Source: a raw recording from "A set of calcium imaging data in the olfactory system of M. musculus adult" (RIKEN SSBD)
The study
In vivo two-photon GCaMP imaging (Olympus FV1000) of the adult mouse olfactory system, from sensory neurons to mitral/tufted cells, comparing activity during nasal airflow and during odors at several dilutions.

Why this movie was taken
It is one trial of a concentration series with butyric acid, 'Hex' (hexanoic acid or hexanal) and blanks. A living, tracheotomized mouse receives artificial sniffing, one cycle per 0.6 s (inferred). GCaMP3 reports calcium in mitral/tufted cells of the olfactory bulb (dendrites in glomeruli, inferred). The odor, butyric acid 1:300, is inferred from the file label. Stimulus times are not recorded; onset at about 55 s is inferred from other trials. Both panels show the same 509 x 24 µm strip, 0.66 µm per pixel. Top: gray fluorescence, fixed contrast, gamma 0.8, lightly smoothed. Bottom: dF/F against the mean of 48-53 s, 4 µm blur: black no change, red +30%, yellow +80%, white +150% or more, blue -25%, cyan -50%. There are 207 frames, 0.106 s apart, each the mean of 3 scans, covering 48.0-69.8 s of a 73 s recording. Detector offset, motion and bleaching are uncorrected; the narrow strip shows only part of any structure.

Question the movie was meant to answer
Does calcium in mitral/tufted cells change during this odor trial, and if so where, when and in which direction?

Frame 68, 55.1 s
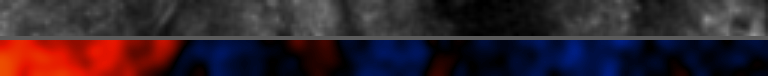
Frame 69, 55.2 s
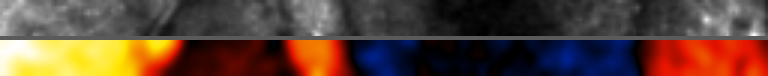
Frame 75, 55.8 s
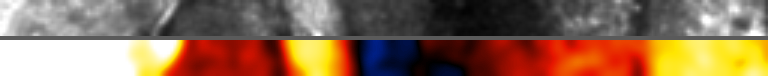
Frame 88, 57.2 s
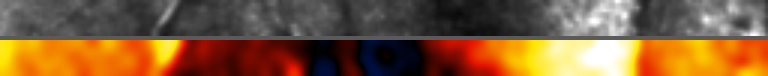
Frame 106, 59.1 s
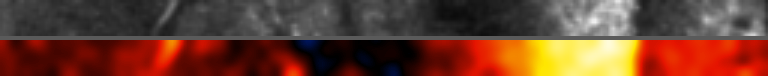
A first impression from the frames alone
Glomeruli join in one order at onset and change in roughly the reverse order after offset, as if each had its own preferred odor concentration. Seen in frames: outer cells rise first (55.1 s), then the seam-side and far-end tufts (55.2 s), and the tuft beyond the gap last (about 55.7 s). After the probable offset near 61.4 s, the last to join collapses first. The far-end glomerulus then reaches its largest values (62-63 s) and declines. The two early, fast-fading responders reactivate only from about 65 s. Earlier notes say the seam-side and far-end tufts respond weakly even in the blank, while the tuft beyond the gap needs 1:300. Inference: the most sensitive receptor channels may be silenced at high concentration and re-emerge as residual odor thins. Depolarization block of sensory neurons or strong feed-forward inhibition could silence them. The sequence after offset would then read out falling concentration. Sensory neurons losing spikes at high odor concentration is established in other work; it is not shown here.

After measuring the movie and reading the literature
Silenced smell channels come back after odor stops
In one mouse, two patches of olfactory bulb that fired first to a strong odor fell silent while it was still presumed to be on and started again about 2 to 4 seconds after it stopped, possibly because leftover odor was still being sniffed, but the odor itself was never measured.

The tests that would settle the cause could not be run: no odor measurement after offset, no sensory-axon imaging, one trial per dose, one mouse.

What is seen. At butyric acid 1:300 the outer, seam-side and far-end regions respond within one sniff (55.09-55.20 s), the tuft beyond the gap one sniff later (55.83 s). Outer and seam then lose nearly all their response while odor is presumably still on, and their airflow ripple drops below every blank window. Near 61.4 s the late tuft collapses within a second, the far-end tuft rises to its largest sniff-averaged value (62.7 s) and declines, and seam (64.9 s) and outer (65.7 s) return. The first reader's sequence is real in this movie, but three of its onsets are not separable, and the oblique line and dim tuft do not follow it. A delayed return of at least one early region occurs in 3 of 4 odor movies and not in the blank.

Dose gives mixed support. Outer fades more, and returns more strongly, at the higher dose in 2 of 2 odors, also with clipped pixels removed. But seam returns earlier at low dose only for butyric acid; for Hex it is later. Seam fade is likewise dose-graded for butyric acid and reversed for Hex. The first response is not smaller at high dose, so silencing develops with time and 'preferred concentration' is not shown.

Two further measurements bear on cause. In 2 of 5 returns, both after butyric 1:300, the activity is locked to sniffs at a phase about 75-120 deg from the airflow phase, in every subregion tested. I infer that odor was still reaching the nose there. The other three returns are at or near airflow phase, so rebound is not excluded for them. Second, the dim tuft regains its ripple right after offset while outer and seam stay quiet for seconds, so general lateral inhibition does not explain the silence. Yet ripple also disappears after offset in regions that had not been silenced (outer after Hex 1:8100, far-end after butyric 1:8100), so post-response adaptation is a simpler account than high-dose block.

I favor adaptation plus residual odor for the 1:300 return (0.65), with recovery and falling concentration not separated. Averaging of three scans, the narrow strip and the excerpt limit latency and extent but could not create a return seconds later.

Nearest opened work is PMC8059884: concentration-dependent adaptation of M/T input. PMC13066794 reports post-odor activity, mostly in glomeruli other than those excited. The delayed return of the same glomeruli was not found in print, but the probable source paper and two close papers could not be opened.

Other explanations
1. Recovery from adaptation sets the return time, with residual odor roughly steady (0.35 as main timer, falling concentration 0.3, both 0.2). For: full-size first response; slow regrowth after Bua 1:300; post-offset silence also after a sustained low-dose response. Against: seam after Bua 1:8100 and outer after Hex 1:100 peak near 66 s and decline. Phase drift in outer after Bua 1:300 (80 to 44 deg) exceeds the drift of the dim reference there (about 11-15 deg), but mixing with baseline ripple and amplitude growth also moves phase: a synthetic control shifted fitted phase toward baseline by 11-26 deg.

2. Rebound or release from bulb inhibition without odor (0.25). For: reported in mouse glomeruli (PMC13066794); dim tuft rebounds here; 2 of 5 returns (seam, Bua 1:8100 and Hex 1:100) have airflow-like phase and only 1.4-2 times baseline ripple. Against: 3 of 5 returns have about 5 times baseline ripple, and 2 of these keep an odor-like phase.

3. Inhibition private to these glomeruli, scaling with sensory input (0.3 as main cause of silence). For: non-monotonic M/T dose curves, strongest in sensitive glomeruli (PMC11908152). Against: silence outlasts odor by seconds. Not excluded without axon imaging.

4. Motion, bleaching, saturation, projection or averaging (<0.03 for the return). Shifts at most about 0.25 um in any movie; the result is unchanged with never-clipped pixels, though up to 31% of seam pixels clip at the Hex 1:100 peak. Each frame is the mean of 3 scans, about 5.6 frames per sniff, which blurs latencies but cannot make a 2-4 s gap. The 24 um strip and the 48-69.8 s excerpt hide the rest of each glomerulus and the end of the return.

5. Second odor pulse near 64-65 s (0.05). Against: times differ by region and movie; beyond-gap does not respond again.

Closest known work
Nearest opened: PMC8059884 (passages read), glutamate input to mouse M/T dendrites. Same: raising concentration turns sustained sniff-locked signals into strongly adapting ones in some glomeruli and recruits others; M/T suppression goes with reduced input. Differs: no delayed return of the same glomeruli after offset in the passages read. Left as new: that return in 3 of 4 odor movies of one mouse, and its odor-like sniff phase in 2 of 5 returns.

PMC13066794 (passages read): post-odor activity in mouse M/T glomeruli and locust. Same: seconds-long post-odor activity. Differs: OFF ensembles nearly exclusive of ON ensembles, attributed to release of inhibition; dose dependence named as untested.

PMC11908152 (passages read): non-monotonic M/T dose curves in sensitive glomeruli, modelled by inhibition. Differs: no offset sequence in the passages read.

PMC4585128 and PMC8474650 (abstracts only): habituation from reduced peripheral input; bulb contribution to adaptation.

PMC7335155 (passages read): antagonism in sensory neurons; no offset return found.

Not open: Lecoq 2009 (PMC6666444) and Patterson 2013, odor afterimage (PMC3761593). Either could hold the same sequence.

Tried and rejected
Motion and saturation as cause: rejected. Strict onset order among the first three regions: rejected as finer than the frame interval warrants. An order fixed across odors: rejected; outer and seam return together after Hex 1:100 (63.69, 63.86 s). 'Later return after a stronger dose' as a rule: rejected; 1 of 2 for seam. 'Phase retraces the dose axis' as a general claim: narrowed to 2 of 5 returns; Hex outer and both other seam returns are at or near airflow phase within clock error. Silence specific to high dose: rejected, since ripple also vanishes after offset in outer after Hex 1:8100 and far-end after Bua 1:8100. Far-end phase moves in the opposite angular sense to outer, and angle wrap makes 'earlier' or 'later' undecidable, so no latency claim is made. Simple airflow return as the cause: rejected for outer and seam after Bua 1:300, not for seam after Bua 1:8100 or Hex 1:100. A first script's return thresholds were inflated by pre-onset cycles; fixed thresholds replaced them. No washout constant was fitted: two doses, one trial each.

